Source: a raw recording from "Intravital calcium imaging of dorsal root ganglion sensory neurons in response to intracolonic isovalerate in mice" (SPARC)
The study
The authors image the exposed L6 dorsal root ganglion of live, isoflurane-anaesthetised NaV1.8-GCaMP6s mice while isovalerate (200 μM) is given into the colon through a rectal catheter. In a separate group, alosetron, a 5-HT3 receptor antagonist, is given 10 minutes before isovalerate. Both sexes were used (16 females, 22 males).

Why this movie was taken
It is one of many recordings, collected to compare sensory neuron activity at baseline and after isovalerate, with and without alosetron. This one is from a male in the alosetron plus isovalerate group; Image1 and Image2 of the same mouse are separate files. Grey is GCaMP6s in NaV1.8 neurons, brighter when calcium rises. Single confocal view, 191 frames, about 1 per second, 0 to about 193 s, 1.66 µm per pixel. Lightly smoothed, gamma 0.7, one contrast for the whole movie, set separately for each movie, so brightness cannot be compared between movies. Movement is not corrected. The enema time and the protocol step covered are not recorded; the file may contain no stimulus. It was not chosen for what it shows and may be uneventful.

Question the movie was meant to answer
Does the calcium signal of individual ganglion neurons change during the recording, and if so, in which cells and when?

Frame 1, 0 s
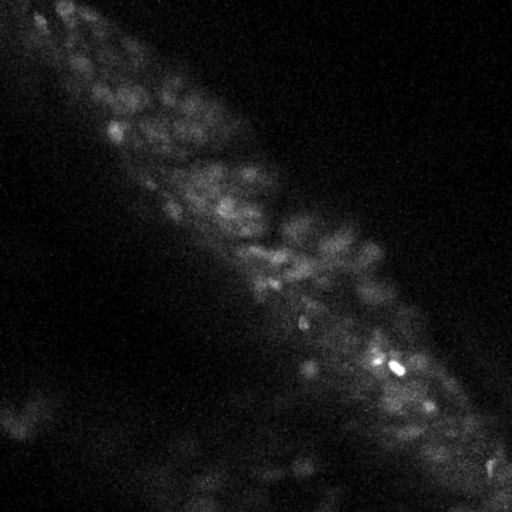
This is the L6 dorsal root ganglion, where the cell bodies of sensory neurons lie packed together, each normally wrapped by satellite glia that this reporter does not label. GCaMP6s is in NaV1.8 neurons, mostly nociceptors, and only some of those at this level are expected to supply the colon. From other work, isovalerate stimulates enterochromaffin cells in the gut lining to release serotonin, which opens 5-HT3 cation channels on nearby afferent endings. Spikes that travel back to the ganglion can invade the soma and open voltage-gated calcium channels, so GCaMP6s brightens. Alosetron blocks 5-HT3 receptors, so this treatment group tests how much of the colonic response needs that step.

At this moment most somata form a band of dim, overlapping profiles, consistent with low resting calcium. One compact, elongated profile toward the lower end of the ganglion is extremely bright, with a smaller bright neighbour. These could be neurons already active, strong expressers, or cells with calcium raised by injury; a single frame cannot separate these. A small cell nearby has a brighter rim than centre, as expected when GCaMP is excluded from the nucleus. Blurred somata probably lie out of focus, so their dimness is weak evidence of silence. Nothing here shows whether isovalerate has reached the colon.

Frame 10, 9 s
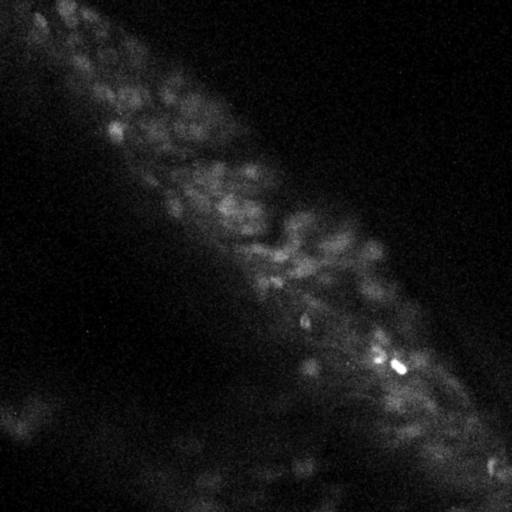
Two small NaV1.8 neurons already show calcium transients in these nine seconds, while most somata stay near rest. One, a small soma below the brightest cell, fades from the first frame, losing half its excess signal in about 3 s and merging with its surroundings by 9 s. That pace suits a neuron clearing calcium after spikes fired just before the recording began, with GCaMP6s slowly releasing it. The other sits just above the brightest cell's neighbour: it starts to brighten at about 3 s, peaks near 7 s and is falling again by 9 s. The cells around both hold steady, so spikes opening voltage-gated calcium channels explain these changes better than a focal shift. The tissue does drift slightly, and a curved, fibre-like structure near the lower edge becomes clearer, so the fainter details remain uncertain.

The brightest cell stays at the display's ceiling throughout, which weakens the idea of a single brief transient already ending at the start. Sustained firing, strong expression or injury-raised calcium all remain possible, and clipping could hide fluctuations. Neither this activity nor the quiet of the other cells can be linked to isovalerate or alosetron, because the enema time is unknown.

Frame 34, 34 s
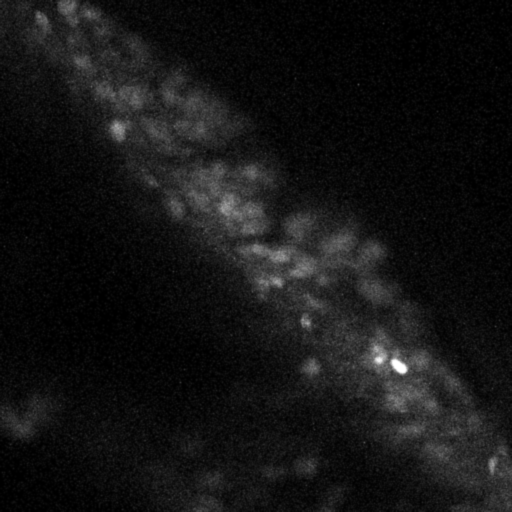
One NaV1.8 neuron at the ganglion's edge fires briefly while the rest stay quiet. It is the outer cell of two adjoining somata upstream of the brightest cell: its GCaMP6s signal climbs from about 13 s, peaks near 17 s and is back to its starting level by about 26 s. The inner cell of the pair does not brighten with it, which argues for calcium entry during a weak spike burst, followed by clearance, over a focal shift. The other dim somata keep roughly the same brightness, so any firing there was probably too sparse to raise somatic calcium detectably, at least in the cells that are in focus.

The small ring-like neuron alternates between a rim with a dark nucleus and a more filled profile with a brighter lower edge. Because this reverses repeatedly and its overall signal stays level, the optical section is probably moving through the cell, rather than calcium rising inside it.

The brightest cell remains clipped. GCaMP6s signal from a brief burst would normally fall substantially over this time, so a steadily high calcium level or strong reporter content is more likely, although the clipping could still hide some decline. Its bright neighbour also persists without a clear transient.

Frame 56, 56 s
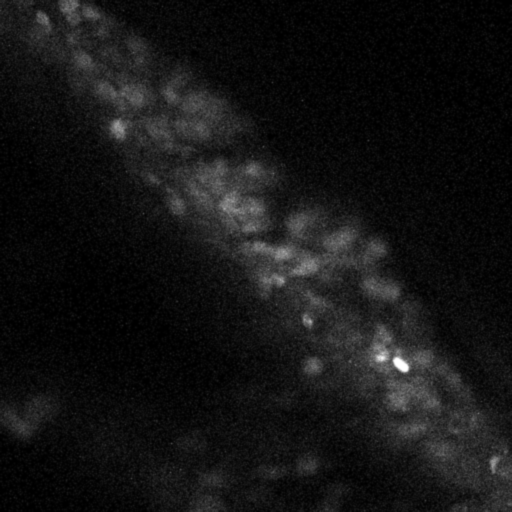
One neuron in the middle of the ganglion fires a clear burst, and a few others respond weakly within the next ten seconds. The mid-ganglion cell's GCaMP6s signal is at baseline at 42 s, peaks at 44 s, loses half its rise in about 3 s and is close to its starting level by 52 s. Adjacent somata do not brighten with it, which argues against a focal shift. A fast rise and slower fall suit spikes opening voltage-gated calcium channels, followed by calcium clearance and slow release from the indicator. A soma near the lower end of the ganglion also rises slightly at 44 s.

From about 50 s three weaker cells respond within some three seconds: a small soma between the ring-like neuron and the bright pair, the outer cell of the edge pair, which also fired at 17 s, and the soma just above the brightest cell's neighbour, which also fired at 7 s. The first is small and faint, but it brightens within two seconds and fades over about five while its surroundings hold steady, so a transient is more likely than movement.

Such scattered responses could be spontaneous firing or input from any tissue this ganglion serves. They cannot be assigned to the colon, or taken as escape from alosetron block, without the enema time. The brightest cell stays clipped.

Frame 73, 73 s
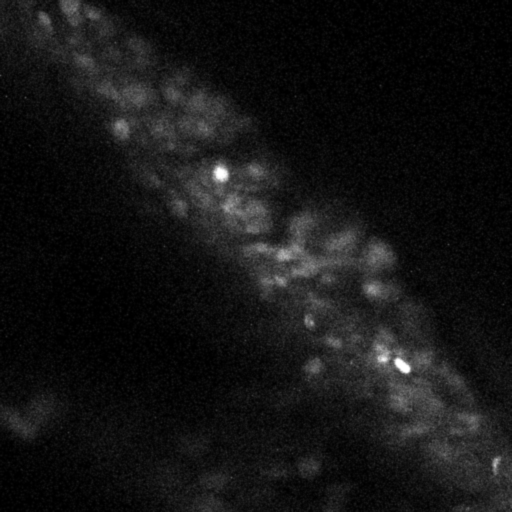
Several NaV1.8 neurons now become active within about six seconds of each other, after a mostly quiet spell. The clearest, a compact soma in the upper-middle ganglion, is indistinct through 65 s, bright at 67–68 s, somewhat dimmer at 70 s and brightest at 73 s. This two-step rise suggests repeated spike bursts, with fresh calcium entry before the indicator has recovered. Its neighbours barely change at 67 s, so a focal shift is unlikely.

The inner cell of the pair near the opposite edge brightens within about a second at 69 s and stays raised at 73 s, while the outer cell is still at rest, so the two fire independently. The soma beside the pair also brightens and looks fuller.

By 72–73 s the small soma between the ring-like neuron and the bright pair brightens again, as it did at 51 s, in the same place and to a similar height. That repetition favours another spike burst over a tissue shift. A soma near the ganglion's lower end also climbs slowly from about 70 s.

Near-synchronous onset in separated cells suggests a shared input, perhaps colonic or mechanical, though some of these cells also fire alone, so chance remains possible. Without the enema time, it cannot be called isovalerate activation despite alosetron.

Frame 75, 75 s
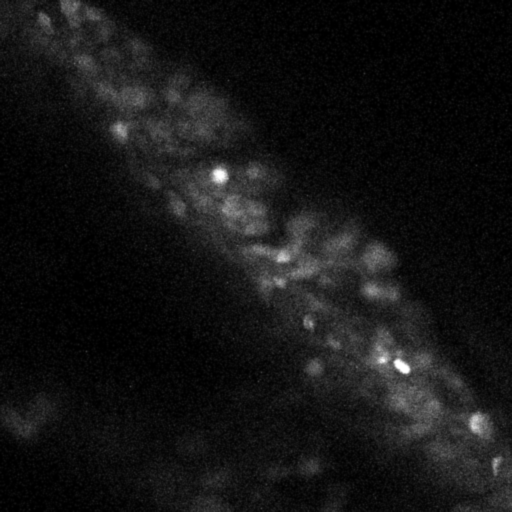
Another NaV1.8 neuron, near the lower end of the ganglion, now joins the active group. Its soma is a dim, poorly defined profile at 73 s, clearly brighter at 74 s and brighter again at 75 s, when its round outline stands out. The brightest cell and most nearby somata barely change, so calcium entry during a spike burst explains this better than a focal shift. The climb over about two seconds suits continued spiking plus the slow rise of GCaMP6s. One side of the soma is brighter, perhaps because of an off-centre nucleus or an overlapping cell.

In the pair near the ganglion's edge, the dimmer half also brightens while the first half stays raised. This supports two adjoining neurons, although slight tissue movement could contribute. The upper-middle neuron remains bright, so its calcium has not yet cleared.

Staggered recruitment of separated cells within about eight seconds strengthens the case for shared input, but does not identify its source.

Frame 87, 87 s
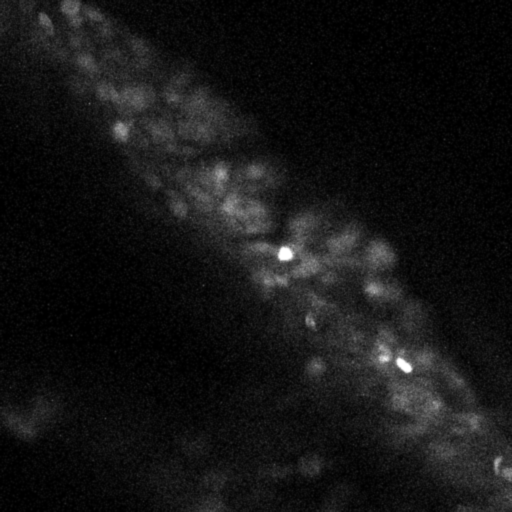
Activity spreads to more NaV1.8 neurons while some earlier responders recover. The compact mid-ganglion soma that fired at 44 s is only modestly bright at 75 s, reaches the display's ceiling at 76 s and stays there through 87 s. This is probably sustained or repeated spiking that keeps calcium entry ahead of clearance, although clipping hides any fluctuation. A dimmer soma adjoining it gives a separate, shorter peak at about 82 s, as does a faint soma farther up the ganglion.

The small soma below the brightest cell, which was fading when the recording began, fires again: it rises from 79 s, peaks at 80 s, loses half its rise in about 4 s and is much dimmer by 87 s. The upper-middle neuron holds its level until about 80 s and then declines, consistent with calcium clearance and slow GCaMP6s release. In the edge pair, the outer cell fades while the inner stays raised, supporting two separate cells.

The lower-end neuron loses most of its signal by 77 s, so its main burst was probably brief, but it stays above its earlier level and rises slightly again near 84 s, suggesting weaker continued firing.

The spread-out onsets and unequal durations argue against one synchronous volley, but a shared, lasting stimulus or independent firing both remain possible.

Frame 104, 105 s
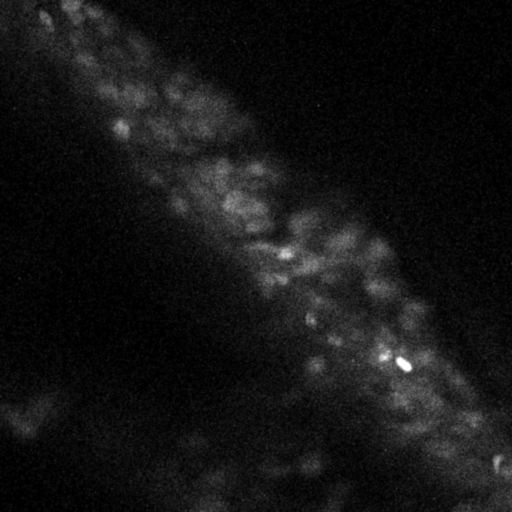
A second group of NaV1.8 neurons fires together at about 88–96 s, and the longest-responding neuron then stops or greatly slows its firing. An edge soma upstream of the brightest cell peaks at 90 s and is mostly down by 93 s. A soma just below the clipped mid-ganglion cell climbs in steps from 88 s to a strong peak near 95 s. The dimmer soma adjoining the mid-ganglion cell peaks again near 94 s, and a soma beside the compact upper-middle neuron brightens briefly at 90–93 s. The upper-middle neuron itself, active from 67 s, jumps within about a second at 93 s and recovers by about 102 s, suggesting repeated bursts. Overlapping responses in separated cells make a shared input plausible, though not proven.

The mid-ganglion soma stays clipped until about 97 s, then dims progressively to 105 s, when it is still slightly raised. A single brief burst would be unlikely to hold GCaMP6s high for some 20 seconds, so calcium entry was probably sustained, with clearance prevailing once spiking waned. The inner cell of the edge pair, raised since 69 s, also declines.

By 105 s activity is subsiding, although the small soma between the ring-like neuron and the bright pair gives its third transient, about 32 s after its second. Waning input, adaptation or intermittent spontaneous firing could explain the decline; alosetron's role remains unknown.

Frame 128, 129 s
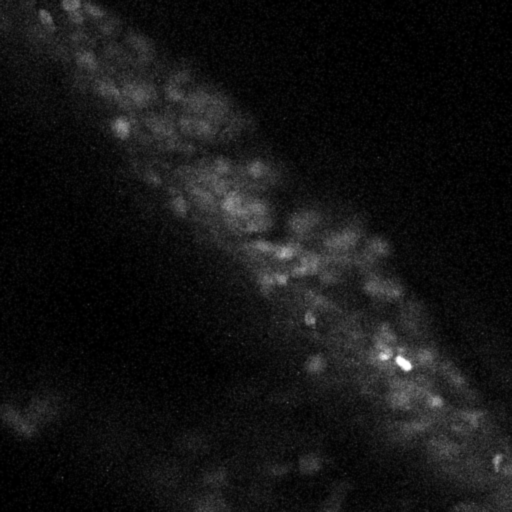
The clustered firing ends, but several neurons continue with separate bursts and one becomes persistently bright. The outer cell of the edge pair, at rest at 107 s, brightens within about a second at 108 s and stays at that level through 129 s. Earlier it recovered within some 10–15 s of each rise, so continued low-rate spiking that holds calcium up is the likeliest reading. Its inner neighbour does not step up with it, but a small local focal change cannot be excluded.

The mid-ganglion neuron, after clearing most of its calcium, fires one more short burst: it rises at 123 s, peaks at about 125 s and falls by half within 2–3 s, well below its earlier plateau. Its strong, sustained drive has ended, but the cell remains excitable.

The small soma beyond the ring-like neuron fades between about 107 and 113 s, completing its third transient. An edge soma upstream of the brightest cell gives two weak peaks, near 105 and 113 s, probably short bursts. At 129 s the small soma just below the brightest cell stands out again while adjacent somata barely change.

Such staggered firing, partly in cells that had already fired alone, looks more like independent or weak input than continued shared drive, but neither isovalerate nor alosetron can be credited.

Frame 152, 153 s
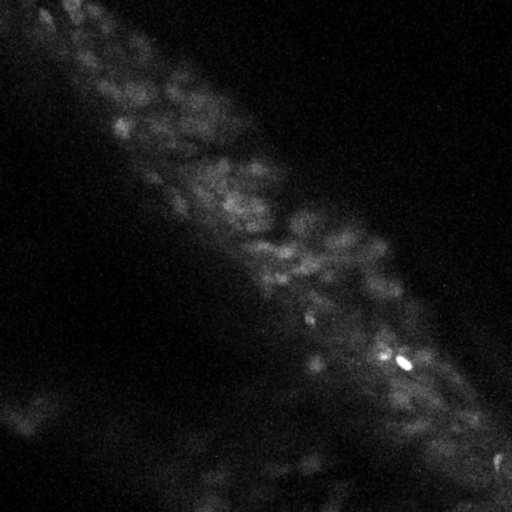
Most of the ganglion is near rest, with brief responses in a few neurons that have fired before. The soma just below the brightest cell peaks at 129 s, loses half its signal in about 3 s and merges with its surroundings by 137 s, so it probably fired a few spikes and then cleared its calcium. The soma just above the brightest cell's neighbour rises weakly near 131 s.

The small soma between the ring-like neuron and the bright pair brightens from about 136 s, peaks near 138 s and is almost gone by 145 s. This is its fourth transient in the same place, of similar height and decay, and its neighbours hold steady. Repeated bursts at intervals of roughly 20–35 s suit a neuron firing intermittently on its own, although a rhythmic peripheral input could do the same.

The outer cell of the edge pair stays raised throughout, so its calcium entry probably continues, while its inner neighbour slowly dims toward its earlier level. The mid-ganglion and upper-middle neurons do not reactivate, so the cluster from about 67 to 105 s now looks like a limited episode. Ended input, adaptation or chance clustering of spontaneous firing could each explain that. The brightest cell remains clipped and uninformative.

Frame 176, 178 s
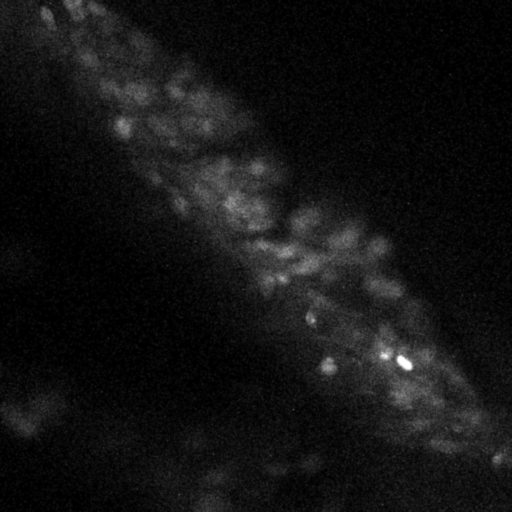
The NaV1.8 neurons show no new spike burst: no soma shows a rise and decay that clearly marks one. The outer cell of the edge pair simply stays raised, as it has since 108 s, consistent with continued low-rate firing, while the other earlier responders remain quiet.

The main change is mechanical. The small profile lying apart from the main band, below the ring-like neuron, holds steady until about 168 s. It then shifts toward the band by most of its own width, roughly 25 µm, within a single one-second frame, becoming brighter and two-lobed, and stays that way through 178 s. No soma could move that far by its own activity. The brightest cell barely moves, so this profile probably sits in looser tissue at the ganglion's margin, perhaps as two adjoining cells. A calcium rise could contribute, but brightening in the same frame as the displacement favours movement into better focus.

Dim, out-of-focus tissue below the ganglion's lower margin fades over the next few seconds, and the elongated profile at the lower end becomes shorter and rounder by 174 s, so the disturbance reaches along this margin. The middle of the ganglion keeps its positions and brightness, so transients recorded there are less exposed to this kind of artefact.

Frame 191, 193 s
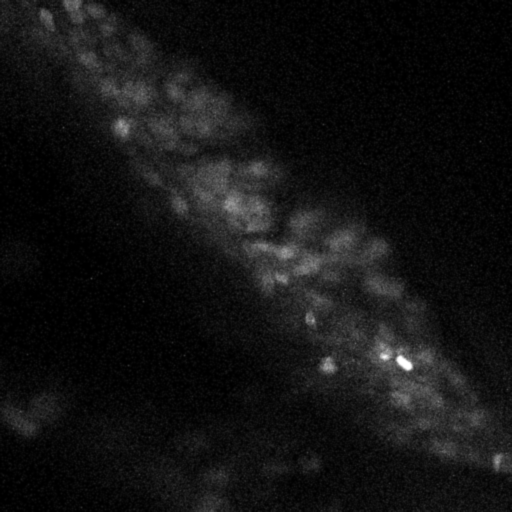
The ganglion ends the recording mostly near rest, but one NaV1.8 neuron fires again. The small soma between the ring-like neuron and the bright pair brightens at about 181 s, stays up for some five seconds and fades by 190 s. This is its fifth transient, at about the same height as before, and it comes about 45 s after the fourth, following gaps of roughly 22, 32 and 33 s. Intermittent intrinsic firing would explain such repetition simply, though a slow peripheral input would too.

The outer cell of the edge pair is still brighter than at the start, so its calcium probably has not been cleared. The mid-ganglion and upper-middle neurons stay quiet, so the episode between about 67 and 105 s remains limited, with only a minority of visible somata clearly recruited.

The marginal profile keeps its displaced position and brightness, with no further decay. That supports a lasting mechanical shift over a spike burst, although a steady calcium rise is not excluded. At the extreme lower end, profiles sharpen and blur as cells drift through the optical section.

The brightest cell stays clipped to the end, favouring strong expression or chronically raised calcium over evoked firing. Without the enema time, neither the episode nor the later quiet can be attributed to isovalerate or alosetron.

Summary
NaV1.8 sensory neurons carry signals from peripheral tissues. Spikes that invade their somata open voltage-gated calcium channels, which GCaMP6s reports. From other work, isovalerate activates enterochromaffin cells (PMC13257258), whose serotonin can excite colonic afferents through 5-HT3 receptors, the step alosetron blocks. Here most somata stayed dim and steady, but about a dozen fired. Sparse, weak transients were present from the start: small cells near the brightest cell at 0 and 7 s, and an edge cell at 17 s. One mid-ganglion neuron fired at 44 s, followed by three weaker cells at 51–53 s. Activity peaked between about 67 and 105 s: an upper-middle soma (67 to about 88 s, again from 93 s), several edge cells, a lower-end soma (75 s), and the same mid-ganglion neuron, which stayed at the display ceiling from 76 to about 97 s. Further cells overlapped at 88–96 s. Probably each fired in bursts, with calcium clearance and slow GCaMP6s release setting the decay. Scattered responses followed, including the mid-ganglion neuron at 125 s and one small soma up to 183 s. One edge cell rose at 108 s and stayed raised nearly to the end. A marginal profile jumped by about 25 µm at 168 s, which was mainly mechanical. The brightest cell stayed clipped throughout.

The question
Yes, calcium changed in a minority of visible neurons, scattered through the recording but mostly between 67 and 105 s. The mid-ganglion neuron is the clearest: a brief transient at 44 s, a clipped plateau at 76–97 s and a smaller transient at 125 s, while most neighbours held steady. The upper-middle soma, the small soma below the brightest cell and the edge pair also changed clearly. Weak responses are less certain one by one, but several recur in the same place after drift is allowed for; clipping hides changes in the brightest cell. The movie cannot say what caused the activity: without the enema time, neither a colonic response nor alosetron's effect can be judged. Spontaneous firing is a real alternative: about 4% of ganglion neurons showed it in mice anaesthetised with ketamine and xylazine (PMC6625980).

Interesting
1. The mid-ganglion neuron fired a brief burst at 44 s, a plateau of about 20 s, and another brief burst at 125 s. In the two other recordings of this mouse, what appears to be the same neuron, judged by its neighbours, also fires repeatedly, so it may be active without any stimulus. I am fairly sure of the pattern, not of its cause. A long recorded baseline, nerve block, electrophysiology and colonic retrograde tracing would test it.

2. A small soma between the ring-like neuron and the bright pair fired five times, near 51, 73, 105, 138 and 183 s, at similar height and with half-decay in 3–5 s. A soma below the brightest cell was bright at 0, 80 and 129 s. Intermittent intrinsic firing or slow rhythmic input, such as gut or bladder contraction, could explain this. I am fairly confident of the repeats; simultaneous pressure recording and nerve block would separate the causes.

3. The outer cell of the edge pair recovered after rises at 17, 51 and about 76 s, but after 108 s it stayed raised. Tonic low-rate firing could hold its calcium up; a small local focal change is less likely but possible. A z-stack series or a calcium-insensitive reference fluorophore would decide. The same reference, with raw unclipped intensities and a viability dye, would show whether the brightest cell is a strong expresser, injured or tonically firing.

